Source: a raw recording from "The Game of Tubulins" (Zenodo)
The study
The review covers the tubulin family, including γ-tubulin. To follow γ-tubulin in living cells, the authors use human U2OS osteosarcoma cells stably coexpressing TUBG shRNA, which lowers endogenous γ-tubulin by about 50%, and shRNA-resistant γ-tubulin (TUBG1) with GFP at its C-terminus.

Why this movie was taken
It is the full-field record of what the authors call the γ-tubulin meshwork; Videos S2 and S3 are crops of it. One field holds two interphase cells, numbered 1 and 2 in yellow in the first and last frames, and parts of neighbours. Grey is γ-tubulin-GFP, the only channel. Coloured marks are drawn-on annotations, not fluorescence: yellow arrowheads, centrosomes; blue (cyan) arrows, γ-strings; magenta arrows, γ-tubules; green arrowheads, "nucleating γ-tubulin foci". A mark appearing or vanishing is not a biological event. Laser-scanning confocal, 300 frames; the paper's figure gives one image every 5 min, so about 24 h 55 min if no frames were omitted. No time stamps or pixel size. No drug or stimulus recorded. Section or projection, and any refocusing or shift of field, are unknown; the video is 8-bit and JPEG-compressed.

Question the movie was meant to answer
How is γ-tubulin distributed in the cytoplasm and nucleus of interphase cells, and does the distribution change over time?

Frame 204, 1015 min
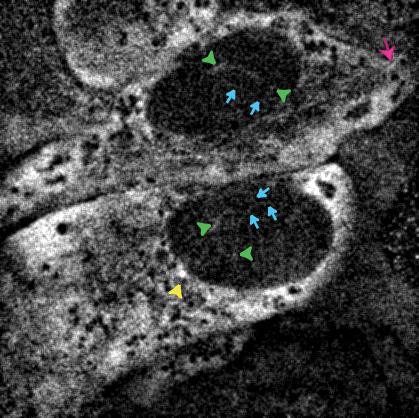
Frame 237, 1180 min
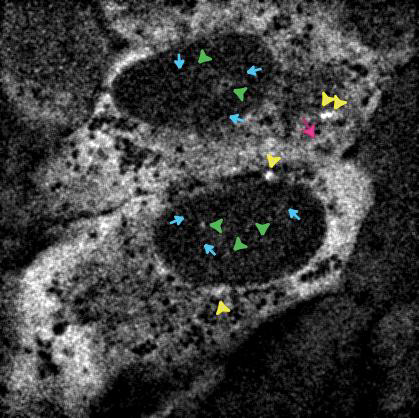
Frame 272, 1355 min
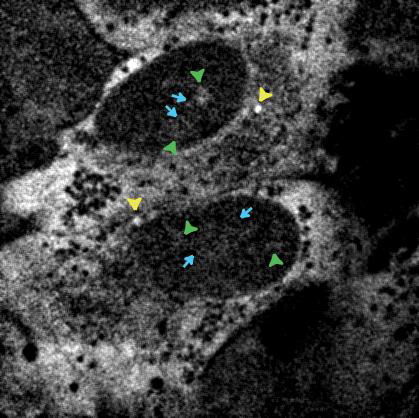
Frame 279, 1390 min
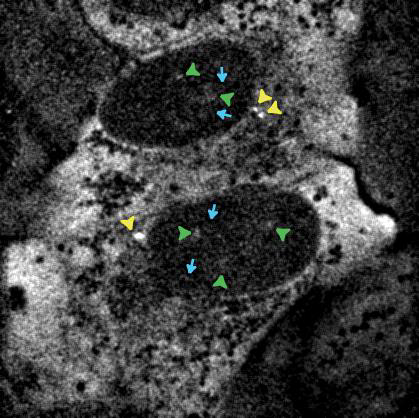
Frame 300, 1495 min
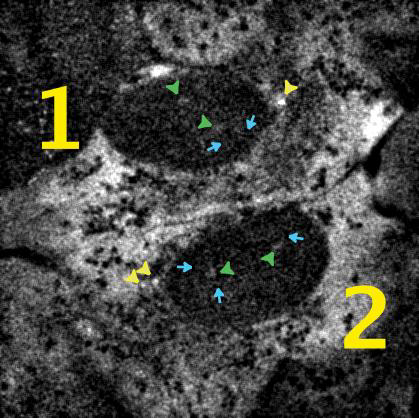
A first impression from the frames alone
Two widely separated centrosomal spots may come back together without division. Seen: at 1110 min the lower cell has one spot on the edge facing the upper cell and another on the opposite flank. The first travels to the nucleus's left end by 1355 min, and the second is lost after about 1210 min. At 1495 min two small spots sit side by side at that left end, with no mitosis. Known: wide separation of duplicated centrosomes usually precedes mitosis. Inference: separated centrosomes may have regathered in interphase, perhaps because γ-tubulin levels alter their cohesion. The simpler reading is that the final pair is one centrosome's two centrioles and the other centrosome is out of plane.

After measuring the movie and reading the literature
Separated centrosome spots: later reunion not shown
In one cell two centrosome spots sat on opposite sides of the nucleus for almost two hours, then one was lost from view; nobody can see them come back together, and the close pair in the last frame may simply be the other spot showing its own two parts.

The tests that would decide this, a z-stack and a centriole marker, cannot be run on this movie. Reunion of the two spots was seen in 0 of 1 cells.

What is seen is a separated state. For frames 222-243 the lower cell carries two γ-tubulin-GFP spots on opposite sides of its nucleus, as two rim tracks, both sharp in frame 243. Their distance falls from 152 to 112 px, which could be read as an approach. But as the upper spot moved left, the flank spot moved right, away from the later meeting place. No mitosis follows in the movie.

The upper spot then slides to the left end while intranuclear foci stay put. The flank spot is lost abruptly after frame 243. Its arc reads 46-63 in 5 of 5 sampled windows before and 33-42 in 15 of 15 after, with one weak author-marked signal at frame 249. Frame 300 alone has a pair, 13 px apart, and its second member is barely above cytoplasm (80 against 71).

Loss from view is weak evidence of movement: the left-end spot vanishes for frames 264-271 and returns. A pair does not need two centrosomes: the upper spot had two peaks in 2 of 2 checked frames while the flank spot was still elsewhere, and cell 1's spot was double in 6 of 7 picked frames, at 4-14 px. The final two are not brighter in sum than the earlier single spot.

Several measurements count against this reading. No single-spot control for doubleness was run, the flank spot is equally elongated, and the final spacing exceeds this cell's earlier 4-7 px. Nuclear area hardly changes across the loss, so a focus shift there is inferred, not measured. The upper spot's signal rises at frame 245, as a sudden merger would predict, though that needs about 112 px of travel in one or two frames. A slow unseen return needs under 2 deg per frame and is feasible.

I give about 70% to one centrosome sometimes resolved in two, with the other out of plane. Cause, mechanism and any γ-tubulin dependence are untested.

The review says only that centrosome positions constantly change. Splitting and rejoining of interphase centrioles is published in U2OS (PMC5918241), and separated U2OS centrosomes move back together on Eg5 inhibition (PMC7262599). Two centrin dots per interphase centrosome are reported in a line of this kind (PMC10488117).

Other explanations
1) Slow unseen regathering during frames 244-300. FOR: distance had fallen by a quarter; about 100 deg of rim in 57 frames needs under 2 deg per frame, within the measured steps (median 3, which includes localisation noise); reversible splitting exists in U2OS. AGAINST: no intermediate position, flank spot was heading the other way, no flux gain at the end. About 12%.
2) Fast merger at frames 243-245. FOR: top flux rises to 20,414 just as the flank spot is lost. AGAINST: about 112 px, or 160 deg, in 1-2 frames against 90th-percentile steps of 7-8 deg; nothing seen in transit. The speed argument assumes no omitted frames. About 4%.
3) The top spot belongs to cell 1. FOR: it appears at frames 219-222 beside cell 1's doublet. AGAINST: that doublet persists, a dark line lies above the spot, and the spot follows nucleus 2. About 4%.
4) One spot is not a centrosome: the flank spot an aggregate, or the second spot of frame 300 a granule or noise (peak 80 against 71 next best). About 10%; the second option also removes the claimed reunion.

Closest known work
Nearest: PMC5918241 (opened, passages): live 3D imaging shows a mother-daughter centriole pair splitting and rejoining, often repeatedly, in interphase Cal51, HeLa, RPE and U2OS cells (split defined as >1.5 µm). Same: U2OS, interphase, reversible. Differs: centriole marker in 3D and the rejoining is seen. Left as new: at most a wider, longer separation across the nucleus in this γ-tubulin line, in 1 cell, with the return not seen.
PMC7262599 (opened, passages): in U2OS cdk1as cells held in late G2, separated centrosomes sit near opposite ends of the nuclear diameter (about 10 µm) and move back together on Eg5 inhibition. Differs: drugs and arrest.
PMC4441491 (opened, passages): U2OS have a robust linker; nocodazole-induced separation in RPE1 C-Nap1 KO cells reverses within 2 h. Differs: linker loss and drug.
PMC10488117 (opened, passages): the same kind of U2OS line with RFP-centrin 2; interphase centrosomes show two centriole dots that follow the GFP-TUBG spots; TUBG1 reduction alters movement. Supports the two-centriole reading; no regathering passage found.
PMC9597181 (opened, passages): cohesion review. PMC9595518, PMC13582872: not opened.

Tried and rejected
Nearest-peak tracking lost the top spot at frames 245-247 and the left-end spot in several frames after 286; those values were not used. The flank track is above 70 in all of frames 222-243, but cytoplasmic peaks of 80-90 are common, so that threshold alone proves nothing; the kymograph and crops carry the claim. Phase-correlation drift failed on a library argument and was not repeated; positions were referred to the nucleus. Flux as a merger test is limited by clipping and focus. Nuclear rotation rejected by eye only. Bleaching rejected: the top spot stays bright after 244.
DATA HANDLING: whether frames are sections or projections is unknown. A single section would create false losses; the 8-frame loss and return of the left-end spot suggests sections (inference). If they were projections, the out-of-plane account would weaken. JPEG noise and clipping could create or fuse 4-7 px doublets. Arrowheads sit beside the spots and I filled them in before the kymograph. Averages blur fast motion. Frames for the doublet test were chosen by hand. Omitted frames would undo the speed argument.

